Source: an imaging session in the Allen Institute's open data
# One picture slowly raises most of the inhibitory cells in a patch of visual cortex

A running mouse watched eight photographs flash on a screen. One of them, number 62 in the set, drew a late and brief response from the inhibitory neurons of its primary visual cortex. Yet whenever that picture kept repeating, four-fifths of those neurons climbed, over about five seconds, to a level that other pictures rarely produced. A small minority sank as they rose. When the pictures ended altogether, the same cells moved in the same directions, only further.

One reading is that most inhibitory cells here were being held down by the stream of pictures, and that picture 62 loosened the hold. A cell's apparent favourite stimulus may simply be the one that suppresses it least. What follows is the evidence for and against that reading, from one hour in one mouse.

## The circuit and the experiment

Cortical inhibitory neurons restrain excitatory cells, and they also restrain each other. Other work has established the main families. Parvalbumin (PV) cells give fast inhibition near the cell body. Somatostatin (SST) cells inhibit dendrites, along with most other kinds of inhibitory cell. VIP cells chiefly inhibit SST cells. Layer 1, at the surface, has inhibitory types of its own. With this wiring, exciting one family can quieten several others.

In this four-month-old male mouse, inhibitory neurons of all families made the calcium indicator jGCaMP8s, so no cell's family is known. The recording followed 615 cell bodies at eight depths, from 40 to 309 µm, in a column 400 µm wide. That spans roughly layer 1 to the bottom of layer 2/3. Response sizes below are changes in fluorescence as a percentage of a cell's usual brightness over the surrounding five minutes. They are not firing rates.

The mouse was at the first stage of change-detection training that uses natural pictures. A picture flashed for a quarter of a second every three-quarters of a second, with grey between. After a run of repeats, typically nine seconds long, another picture replaced it, and a prompt lick earned water.

For 23 minutes the mouse worked well, catching 82 of 102 changes while licking at only 6% of repeats. Then it quit, and caught 4 of the remaining 198. It kept running at about 30 cm/s throughout. The same cells can therefore be compared with and without task performance, at nearly the same running speed.

## Most cells swell under one picture

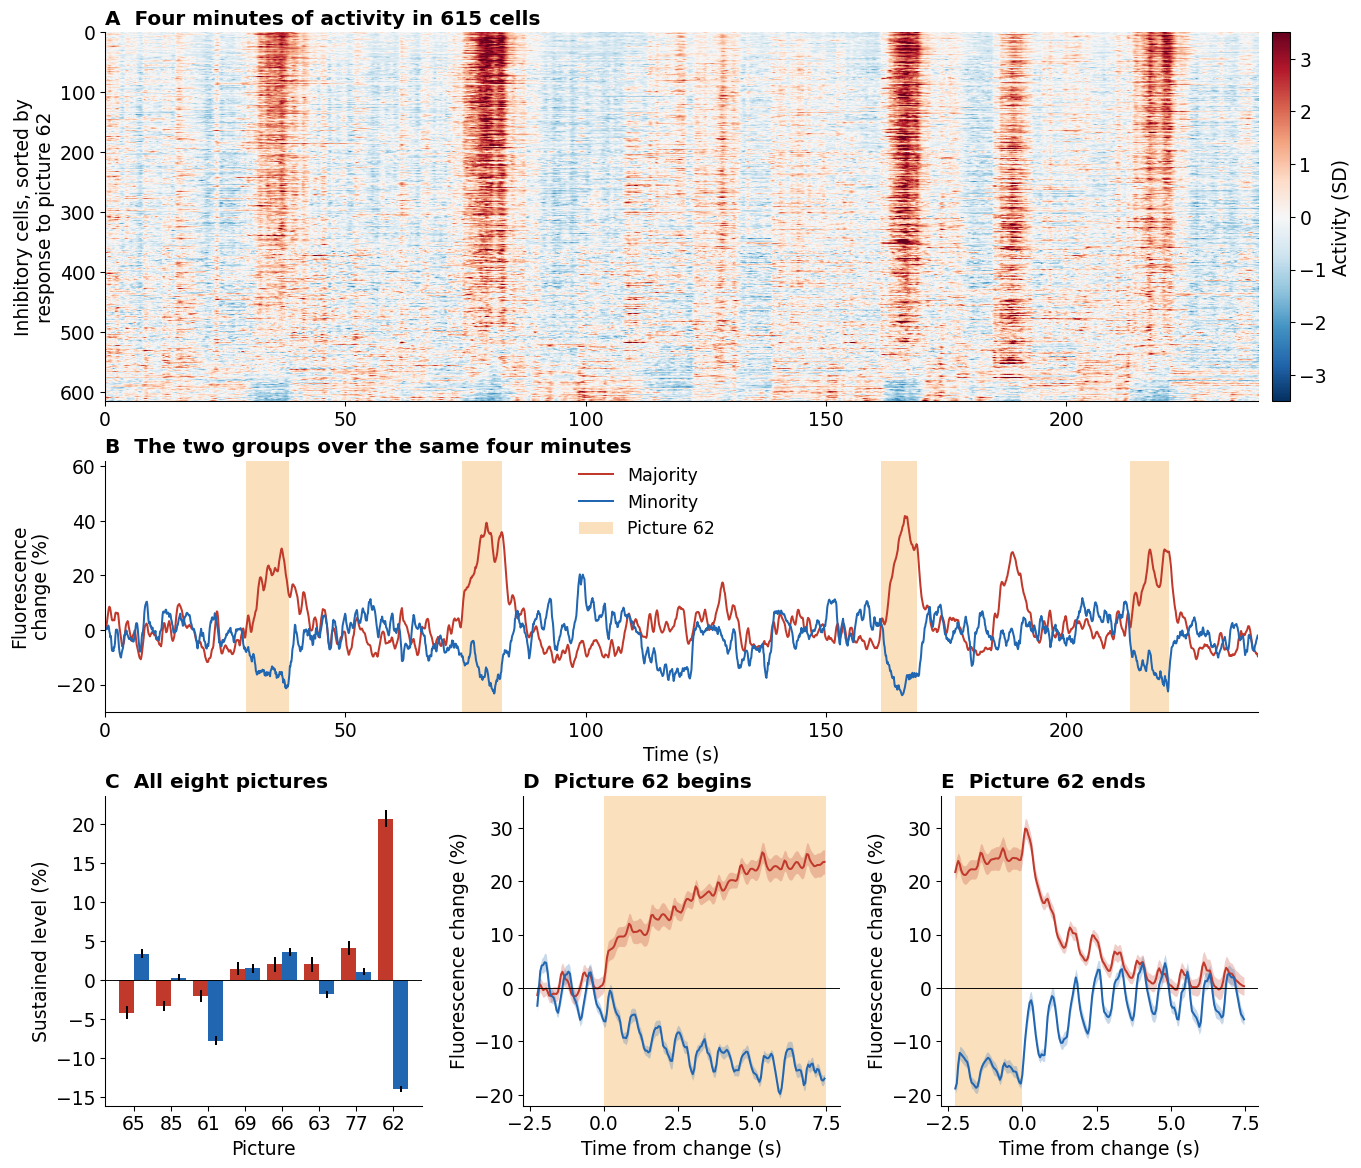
*The majority (red) and minority (blue) are the cells raised and lowered by picture 62. The surge near 190 s came under picture 77. Panels D and E show runs after the mouse quit. Bands and error bars are standard errors.*

A cell's sustained level is its average from the fifth flash of a run onward, grey gaps included. Picture 62 raised this level in 499 of the 615 cells (81%), called the majority from here on. For 430 cells it gave the highest level of all eight pictures. The median rise in the majority was 17%, about seven times the 2.6% bump these cells gave to an ordinary flash.

The swell was very reliable. All 41 runs of picture 62 exceeded the median run of the other pictures. Fewer than 1% of the 283 other runs exceeded the median run of picture 62. Of the cells that rose while the mouse worked, more than 99% also rose after it quit. Between 73% and 88% of cells took part at each depth, and the swell was largest at 165 to 195 µm, where its median was about 26%.

It was also slow. The first flash brought about a third of the final rise, the third just over half, and the plateau came at about the eighth. The level stayed up through the grey gaps, and took one to two seconds to halve once another picture arrived. The cells best tuned to most other pictures also built up over several flashes, though to about a third of the height or less. Slow calcium accumulation may contribute to this time course.

Running does not explain the swell. The mouse ran slightly faster than usual during picture 62, at 35 cm/s, but it ran as fast during picture 66, which produced no swell. Picture identity accounted for 64% of the run-to-run variation in the majority's level, and speed for 6%. Stray light from surrounding axons and dendrites, the neuropil, does not explain it either: 447 cells still rose with the whole neuropil signal removed. The pupil was not available, so a burst of arousal specific to this picture remains possible.

## A deeper, more visual minority goes the other way

Fifty-four cells (9%) fell under picture 62, by a median of 12%. Their decline unfolded over the same few seconds as the majority's rise. They made up 3% of cells at the two shallowest depths and 16% at the two deepest.

These cells behaved more like conventional visual neurons. Their response to a flash was 6.4%, against the majority's 2.6%, and it was still at least half as large again when only deep cells were compared. Their favourite pictures were varied, and picture 62 drove them weakly, so their fall may simply be lost excitation. When another picture replaced 62, they jumped on its first flash, and the majority then slid down over the next several.

The minority's size is less certain than the majority's, because the neuropil around these cells brightened as they dimmed. About a dozen cells fell significantly with no neuropil correction, and 73 fell with the whole neuropil signal removed. So opposing cells exist, but their number depends on the correction. The two groups also fluctuated in opposition during other pictures, with a correlation of about −0.2. That cannot establish mutual inhibition, since without the correction the sign reverses.

Other work suggests an identity for these cells. SST and VIP cells in mouse visual cortex have complementary contrast tuning, with VIP cells favouring faint stimuli and being suppressed by strong ones (Millman and colleagues, eLife, 2020). In auditory cortex, SST cells tightly control the responses of a major type of layer 1 cell (Abs and colleagues, Neuron, 2018). My guess is that the minority is rich in SST cells. The majority is too large to be VIP cells alone, and probably includes several families that SST cells inhibit.

## When the pictures end, the same cells move further

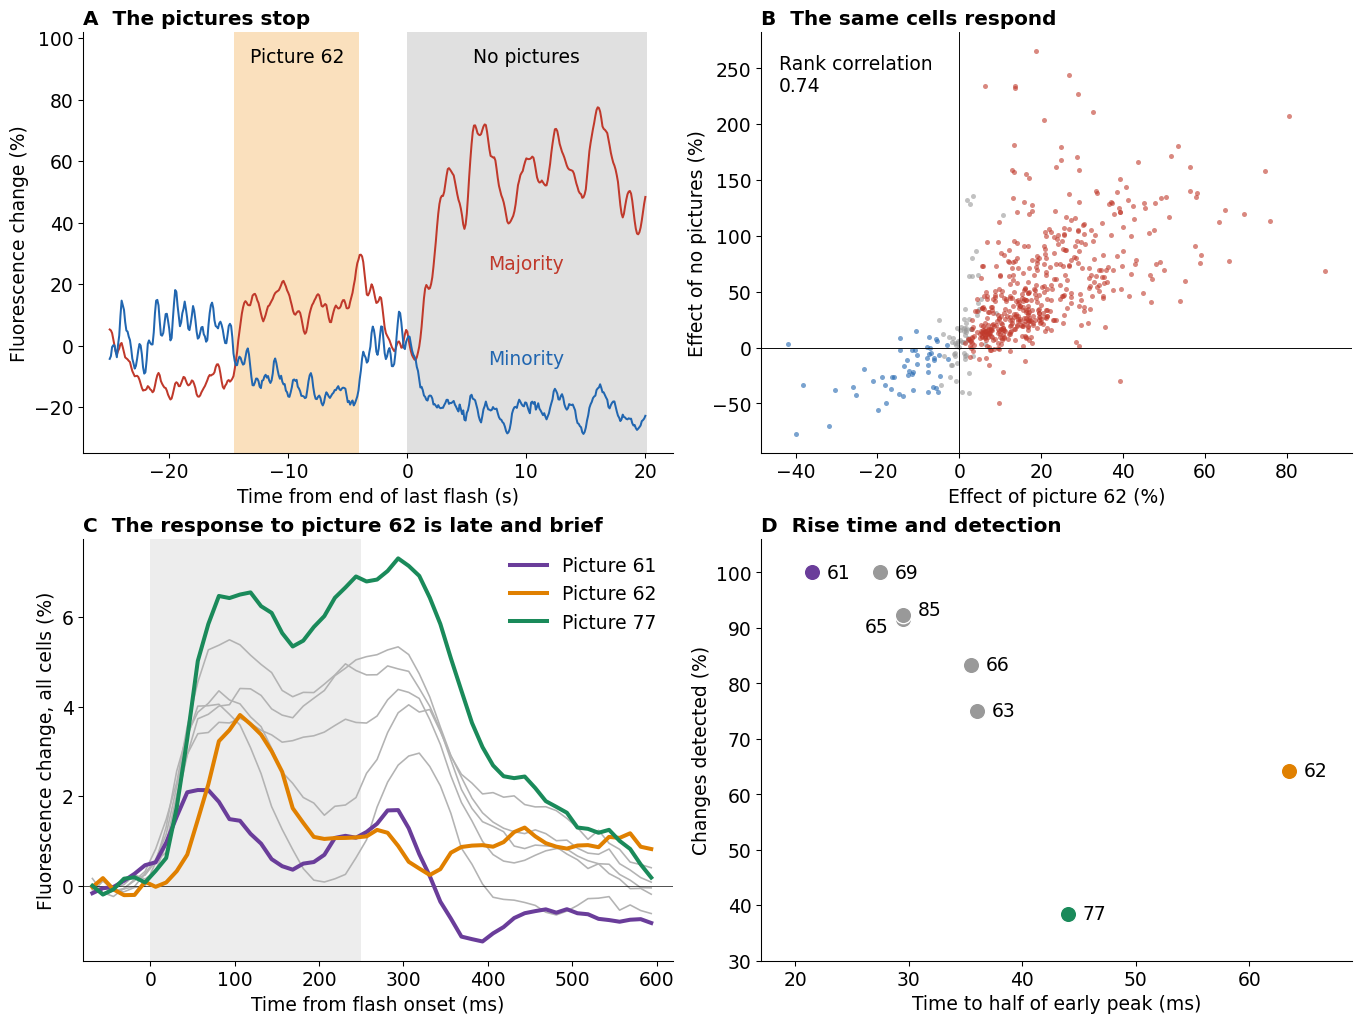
*A and B show the end of the session, with one dot per cell in B. C shows the average response to a repeated flash. D sets each picture's rise time against how often the working mouse detected a change to it.*

If picture 62 works by failing to suppress, then removing the pictures should work better still. The recording continued for 20 seconds after the last flash, presumably with a grey screen. Within about three seconds the majority surged. Compared with their recent level under the other seven pictures, 97% of them rose, by a median of 44%. Meanwhile 85% of the minority fell. Running hardly changed, at 24 cm/s against 25 beforehand.

Each cell's response to picture 62 predicted its response to the empty screen, with a rank correlation of 0.74. No other picture did better than about 0.2. Release from suppression explains this more simply than a visual feature that 499 cells happen to share. It also recalls the finding that, in this task, VIP cells are suppressed by familiar pictures and ramp up when an expected one is left out (Garrett and colleagues, eLife, 2020).

Three observations argue against the simplest version. First, the 20 seconds without pictures before the task produced no surge. The minority was low then, as expected, but only half of the majority were above their early-task level. The final surge happened once, and it may need prior adaptation to the flashes, or surprise at their ending. Second, picture 61 also left the minority below average, about half as far as picture 62 did, yet the majority stayed low too. Third, stronger drive did not mean stronger suppression: picture 77, which gave the largest flash response, left the majority at its second-highest level. A quiet minority is evidently not sufficient. The missing ingredient is unlikely to be running, since the mouse ran both before the task and under picture 61.

## The fast response ranks the pictures differently

On top of its sustained level, nearly every cell gave a brief response to each flash. Flashes excited 532 cells (87%) and suppressed fewer than 20. Here the leading picture was 77, which gave the largest flash response in 289 cells. Picture 62 led in just nine. Its average flash response was under 2%, against 6% for picture 77. The same cell can thus prefer one picture over a quarter of a second and another over five seconds. Plausibly the fast part reflects direct visual excitation, and the slow part the balance that inhibitory cells reach among themselves.

Picture 61 gave an equally small average, and picture 62's early peak was of ordinary height, so size does not single it out. Timing does. The response to 62 reached half of that peak about 20 to 40 ms later than the responses to the other seven, faded quickly, and had almost no second peak when the flash ended. The delay was there on the first flash, before the swell. Faint stimuli are known to evoke late responses, so picture 62 may have little effective contrast in the part of the scene that this column sees. That is a guess, because the pictures themselves were not available.

Rise time also tracked behaviour. The mouse caught all 12 changes to picture 61, the fastest riser, but only 9 of 14 to picture 62 and 5 of 13 to picture 77, the two slowest. Across the eight pictures the rank correlation was −0.95, using rise times from after the mouse had quit. This is a lead rather than a firm result. There are only eight pictures, and timing the rise to a fixed height cuts the correlation to a non-significant −0.5 or weaker. The swell itself did no evident harm to detection: the mouse caught all 13 changes away from picture 62.

## Preferences last, and deep cells share them most

Cells largely kept their ranking of the pictures. A cell's eight sustained levels during the working period correlated with its own levels in the last 22 minutes at a median of 0.87. Leaving out picture 62 gave 0.77, against 0.18 between different cells. There was some real drift, since random halves of the same runs agreed better, at 0.88. Among those seven pictures, 46% of cells kept their favourite, compared with 62% across random halves and 16% by chance.

Together the cells carried a very dependable signature of each picture. Patterns from the working period identified the current picture on 99% of late-session repeats, once each cell's overall level and range were allowed for. This held even in the last 200 ms of the grey gap. Much of that persistence may be lingering calcium, since the firing inferred for that window scored only 44%, with chance at one in eight.

Neighbours were only a little more alike than distant cells at the same depth. With picture 62 left out, the preferences of two cells correlated at 0.33 when they lay 20 to 50 µm apart, and at 0.27 when they lay 200 to 300 µm apart. The same distance in depth gave 0.12, but every such pair includes a superficial cell, and those were diverse even among themselves. Two cells at 40 µm correlated at 0.17, and two at 309 µm at 0.39. Cells at 165 and 309 µm still correlated at 0.32. The deeper cells may pool much the same local excitation, while those in layer 1 may receive more varied input.

## Cells register a change whether or not the mouse acts

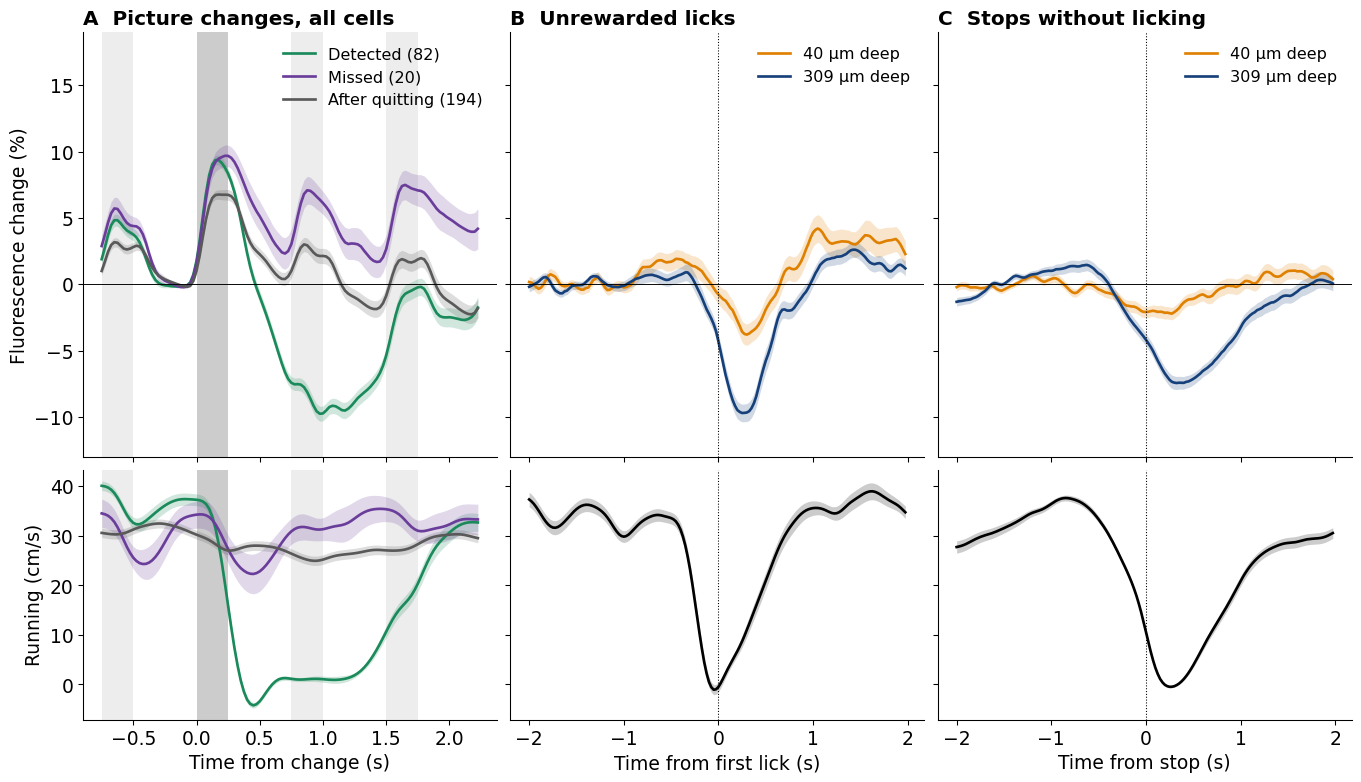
*Activity is above and running speed below. In A, grey bars mark flashes, and the darker bar is the change. In B and C, the usual flash response has been removed.*

While the mouse worked, a new picture evoked an 8.8% response, against 3.9% for the same picture repeated. Nearly two-thirds of the cells showed this boost and almost none the reverse. The boost was about the same on hits and misses, at 5.0 and 4.3 percentage points, although 20 misses could hide a modest difference. It also outlasted the mouse's interest. The ratio of new to repeated responses was 2.3 during work, 1.8 in the ten minutes after quitting and 2.0 thereafter. Adaptation of the inputs carrying the repeated picture would account for it without any decision signal.

The cells gave little warning of a lick. Before 62 mistaken licks at unchanged pictures, activity during the previous flash and gap predicted almost nothing. During the flash that triggered the lick, the pattern across cells separated lick from no-lick flashes with a score of 0.63, where 0.5 is chance and 1 is perfect. Running speed at the same moment scored 0.78, because the mouse braked first: its speed had halved a quarter of a second before the tongue arrived.

After the mouse acted, inhibitory activity fell. On hits the population dropped 12% below its usual course, reaching bottom half a second after the first lick. Most cells in both groups fell, and only about a dozen rose. Reward was not required. Unrewarded licks brought a drop of 7%, and about 140 stops without any licking, mostly after quitting, brought 4%, in broadly the same cells. The drop on stopping grew with depth, from 2% at 40 µm to 7% at 309 µm.

Locomotion is known to raise the activity of PV, SST and VIP cells during visual stimulation (Pakan and colleagues, eLife, 2016). In a mouse that stops to drink, part of what looks like a response to reward is probably the brief loss of that drive. Slowing alone predicts a quarter to a half of the drop on hits. Stopping lowered both groups together, whereas picture 62 pulled them apart.

## Deep cells double in brightness late in the hour

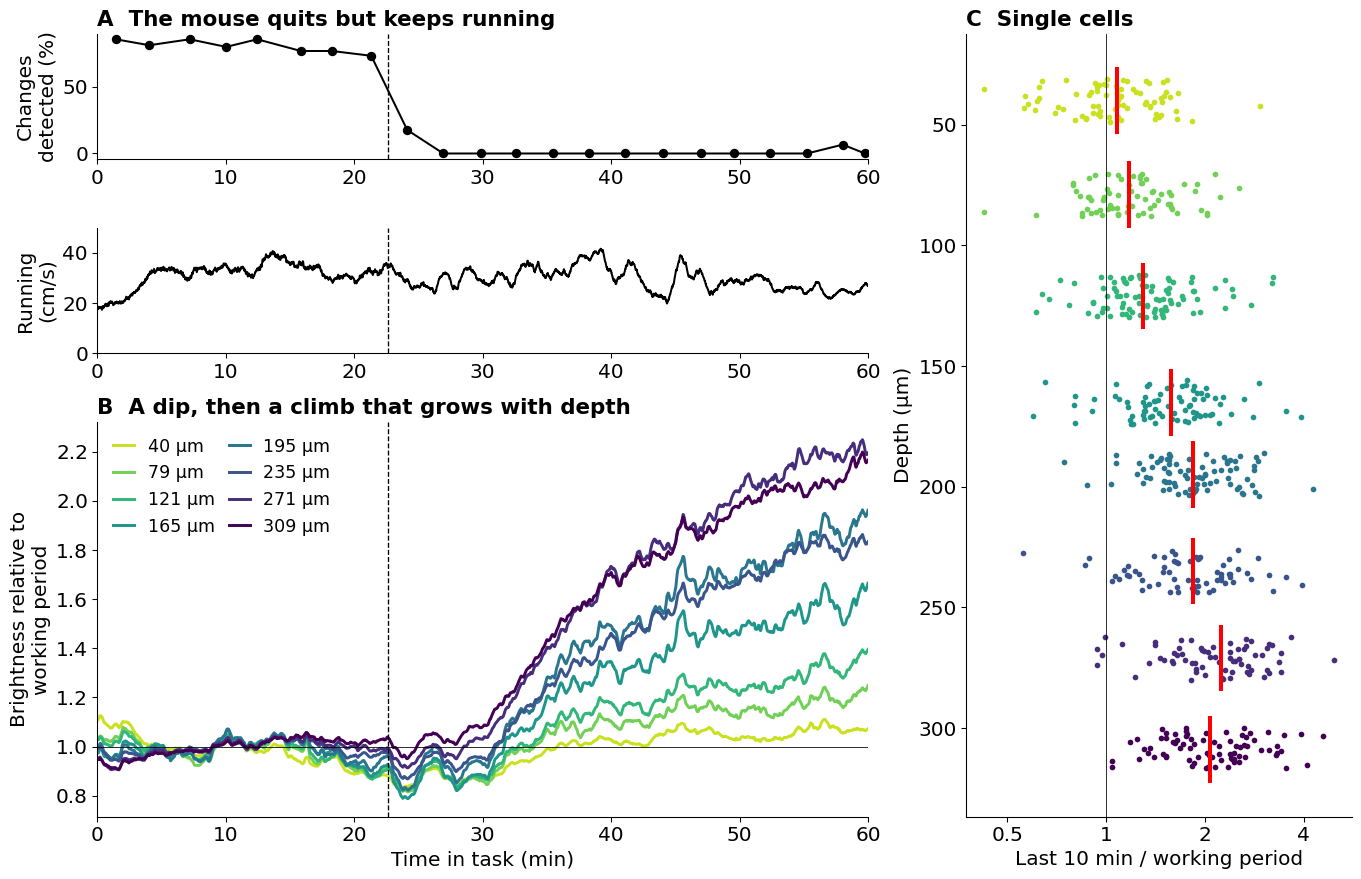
*The dashed line marks quitting. B shows the median cell at each depth. In C each dot is a cell and the red bars are medians.*

The slowest change was large and is the hardest to interpret. In the eight minutes after the mouse quit, the majority dimmed by a median of 10% and the minority brightened by 9%, at comparable running speeds. Then, from about minute 31, brightness began a climb that continued to the end. In the last ten minutes the median cell was 1.08 times its working brightness at 40 µm, 1.6 times at 165 µm, and 2.1 to 2.2 times at the two deepest levels, or 1.6 times there without the neuropil correction.

Several things suggest a change in the cells themselves. The focus moved by 3 µm at most over the session. Close neighbours brightened by quite different amounts, with a correlation of only 0.13. At 40 µm, 43% of cells dimmed, while at 309 µm none did. On the other hand, flash responses in the deepest cells grew nearly in step with their brightness, as an optical change would predict, and the deep neuropil also brightened, by about a third.

A slow shift in neuromodulation as the mouse became sated is one candidate. It licked for the first seven free drops of water offered after it quit, and all but ignored the last eleven. Warming of the tissue by the laser, or a gradual rise in resting calcium, are others. The climb began about eight minutes after quitting, so it is not a direct signature of disengagement, and it should not be read as a doubling of inhibition.

The swell under picture 62 appeared before this climb, during it and at its height, growing from 13% in the working period to 20% in the last 22 minutes. It needed neither reward nor a mouse that was doing the task. Identifying the cells would test the explanation offered here, which predicts that those that sank are mostly SST cells, and that silencing them would let the majority rise under the other pictures too.

